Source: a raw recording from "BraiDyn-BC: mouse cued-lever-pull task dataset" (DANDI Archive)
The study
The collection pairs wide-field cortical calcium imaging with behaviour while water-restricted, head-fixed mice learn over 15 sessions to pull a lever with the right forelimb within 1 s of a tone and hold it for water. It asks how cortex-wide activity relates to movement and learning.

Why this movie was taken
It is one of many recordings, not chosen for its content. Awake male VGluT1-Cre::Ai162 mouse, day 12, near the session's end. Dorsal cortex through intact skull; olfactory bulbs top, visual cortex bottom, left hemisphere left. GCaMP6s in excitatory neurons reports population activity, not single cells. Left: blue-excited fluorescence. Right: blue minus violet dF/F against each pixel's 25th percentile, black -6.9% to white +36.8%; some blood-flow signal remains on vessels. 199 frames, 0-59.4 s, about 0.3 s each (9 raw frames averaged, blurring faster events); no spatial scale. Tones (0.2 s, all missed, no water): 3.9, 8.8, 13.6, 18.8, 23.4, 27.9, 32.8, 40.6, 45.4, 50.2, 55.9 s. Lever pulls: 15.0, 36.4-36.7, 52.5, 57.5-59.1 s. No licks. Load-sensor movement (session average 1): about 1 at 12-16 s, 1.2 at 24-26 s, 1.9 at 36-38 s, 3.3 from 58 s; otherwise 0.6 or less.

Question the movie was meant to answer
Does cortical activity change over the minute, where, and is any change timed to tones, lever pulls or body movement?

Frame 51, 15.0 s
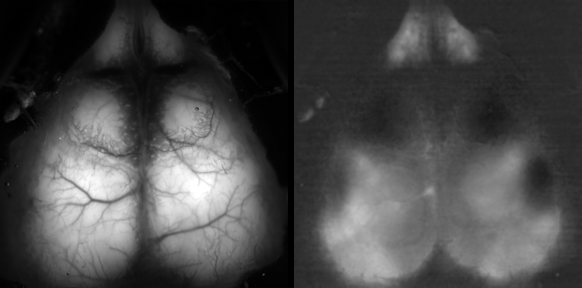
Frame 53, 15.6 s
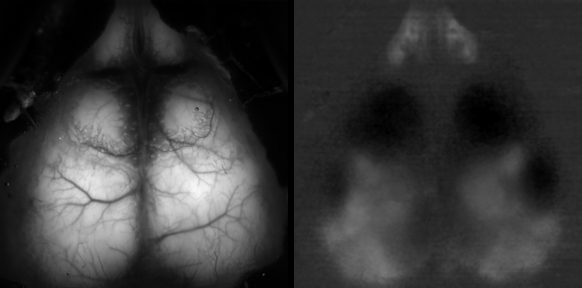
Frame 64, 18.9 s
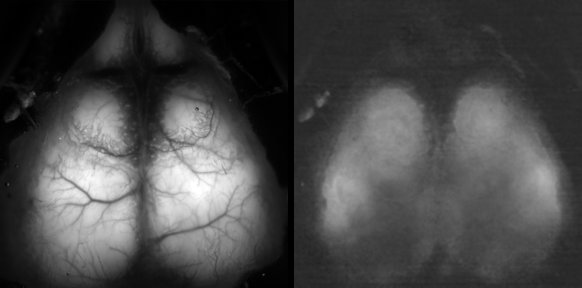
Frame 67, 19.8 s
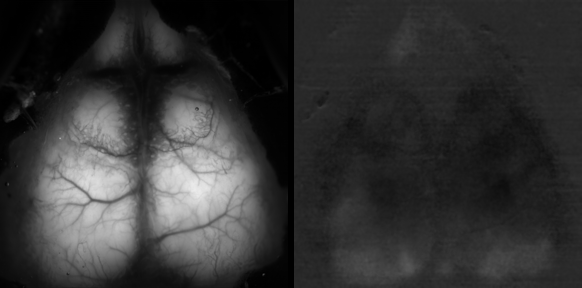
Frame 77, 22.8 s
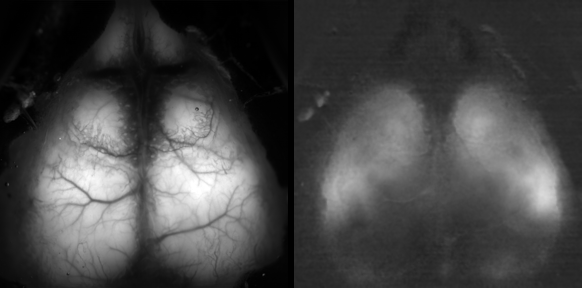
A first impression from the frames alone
One small left somatosensory module repeatedly activates with little or no right counterpart. Frames: a compact patch stands out at 8.4, 27.0 and 40.5 s at almost the same place. A patch slightly more lateral appears faintly at 42.3 s and grows into the left-dominant surge at 43.2 s. The right counterpart is weaker or absent, whereas most other activity is bilateral. The notes describe only the 42.6-43.2 s episode as left-biased. Established: this cortex receives right-body input, and the task uses the right forelimb. Inference: brief right-limb contact with the lever or small grip adjustments below the pull threshold may drive it, or training may have made this module more excitable. None of these moments coincides with a recorded pull. A nearby vessel is a concern, though the patch is broader than the vessel.

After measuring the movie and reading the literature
Brief one-sided touch-cortex patches, on both sides
In one minute from one mouse, a small spot in the left body-touch cortex stood out at the same place in 3 of the 4 named moments, but only one of those was clearly one-sided and the matching right-hand area stood out alone about as often.

What could not be tested comes first: no paw video, continuous lever trace, atlas, raw violet channel or other session of this mouse was available, so cause and any training effect are untested. The test that could be run, comparison with the mirror site, went against the claim.

The patch is real. In 3 of the 4 named moments (8.4, 27.0, 40.5 s) a focus appears within a pixel of the same place in left medial cortex, about 3% above its surround, lasting 3-4 frames with a repeatable shape. Blue fluorescence alone shows it, and the implied violet change there is small at all three moments. The rise also survives without the percentile baseline, so processing is unlikely to have made it. Two cautions: these moments are only about 2 SD above this site's own average, and over the whole clip the implied violet term is not negligible (SD 0.96).

The fourth moment, 42.3-43.2 s, belongs to another site 20 pixels more lateral, with an unrelated time course. Nor is the right side generally absent. At 8.4 and 40.5 s it rises too (7.6 and 8.7% against 10.7 and 14.9%). Only 27.0 s is clearly unilateral, +6.5 against -0.7%.

The right mirror has its own one-sided episodes: left-to-mirror counts are 6-8, 5-6, 3-4, 2-2 and 1-1 over five thresholds, and 4-3 or 4-4 by another rule. Recurring four times is not special: 22 of 436 sites do so, 11 on each side.

Tones do not explain it (p = 0.84). At all 4 recorded pulls the patch rises less than its mirror. In 5 of 5 other movies one-sided medial somatosensory patches occur on both sides; left leads in 3 of 4 other task mice, 8-8 in the fourth, 3-3 in the resting one. That lead is some support for right-limb drive and keeps that rival alive, especially for 27.0 s. A hint that left episodes prefer stillness fails (p = 0.49).

I conclude, by inference, that this is ongoing activity of a body-part area, probably hindlimb or trunk by position, with a fluctuating left-right balance. The nearest opened paper, PMC6510533, reports largely bilateral ongoing activity with a smaller asymmetric part; PMC7026117 reports spontaneous limb-area motifs. The source-paper passages read make no such comparison, though figures were not visible. What remains is one further instance, in one mouse and one minute.

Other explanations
1. Small right-limb or trunk contact or twitch below the pull threshold drives it: about 25% for at least one event, most plausibly 27.0 s. For: one clear unilateral event; left-leading epochs in 3 of 4 other task mice. Against: 9 v 9 in this mouse; at the 4 recorded pulls the patch rises less than its mirror every time (1.1 v 2.5, 4.1 v 8.0, 2.1 v 2.4, 9.2 v 11.9%). At the lateral site the left leads at 2 of 4 pulls (1.4 v 1.0, 9.4 v 6.1) and trails at 2 (5.0 v 6.7, 3.0 v 6.2), so pulls do not exclude that site. Decisive test (paw video) not available.
2. Training made this module more excitable: about 2%. Cannot be tested with one session. Against: equal mirror counts. The pre-training mouse also shows one-sided patches (3 v 3), but it is a different animal and does not rule this out.
3. Vessel or blood-flow artefact: about 4%. Against: blue-only patch and small implied violet at all 3 events. For: neighbouring vessel, and an implied violet term that is not small over the whole clip (SD 0.96).
4. Noise, drift or display scaling: under 1%. Against: repeated shape, 3-4 frames each, drift 0.2 px or less.

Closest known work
Nearest, PMC6510533 (opened at passages): ongoing wide-field activity in awake mice is largely bilateral, with a smaller left-minus-right part; S1 is strongly bilateral. Same: mostly symmetric signal plus an asymmetric remainder. Differs: visual task; small recurring one-sided limb-area patches not described in the passages read.
PMC7026117 (opened at passages): spontaneous motifs in forelimb, hindlimb and whisker S1. Same: spontaneous activation of body-part modules. Differs: voltage dye, mostly anaesthetised, one hemisphere analysed, motifs called bilateral.
PMC5328594 (opened at passages): GCaMP motifs in awake and anaesthetised mice; maps tied to thalamic neurons can be unilateral or bilateral; limb twitches noted. Differs: spike-triggered averages.
PMC6814845 and PMC10097678: search abstracts only, not tested.
Left as new: only this instance, a fixed site in one mouse with about equal mirror episodes.

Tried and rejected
One module for all 4 events: rejected, 3 of 4 share a site. Left only: rejected by mirror counts at 5 thresholds; the same detector finds the named left events. Unusual recurrence: rejected, 22 of 436 sites equal or exceed it. Tone locking: p = 0.84. Quiet/movement side switch: p = 0.49. Vessel and drift: checks.
Processing as a cause: a fixed per-pixel percentile baseline could print a fixed spot, but the focal rise remains against 3 frames earlier. Violet subtraction is not needed, since blue alone shows it. Nine-frame (0.3 s) averaging cannot create a fixed focus but blurs onset, so left-right lead and brief twitches cannot be judged. The one-minute excerpt can make equal or unequal counts by chance.
Earlier L-minus-R peak count (81 v 87, and 38 v 31 above 0.4 SD, left-leading) included midline-vessel and edge peaks; the tolerant version is preferred. Pull maps were too bilateral to locate forelimb cortex.

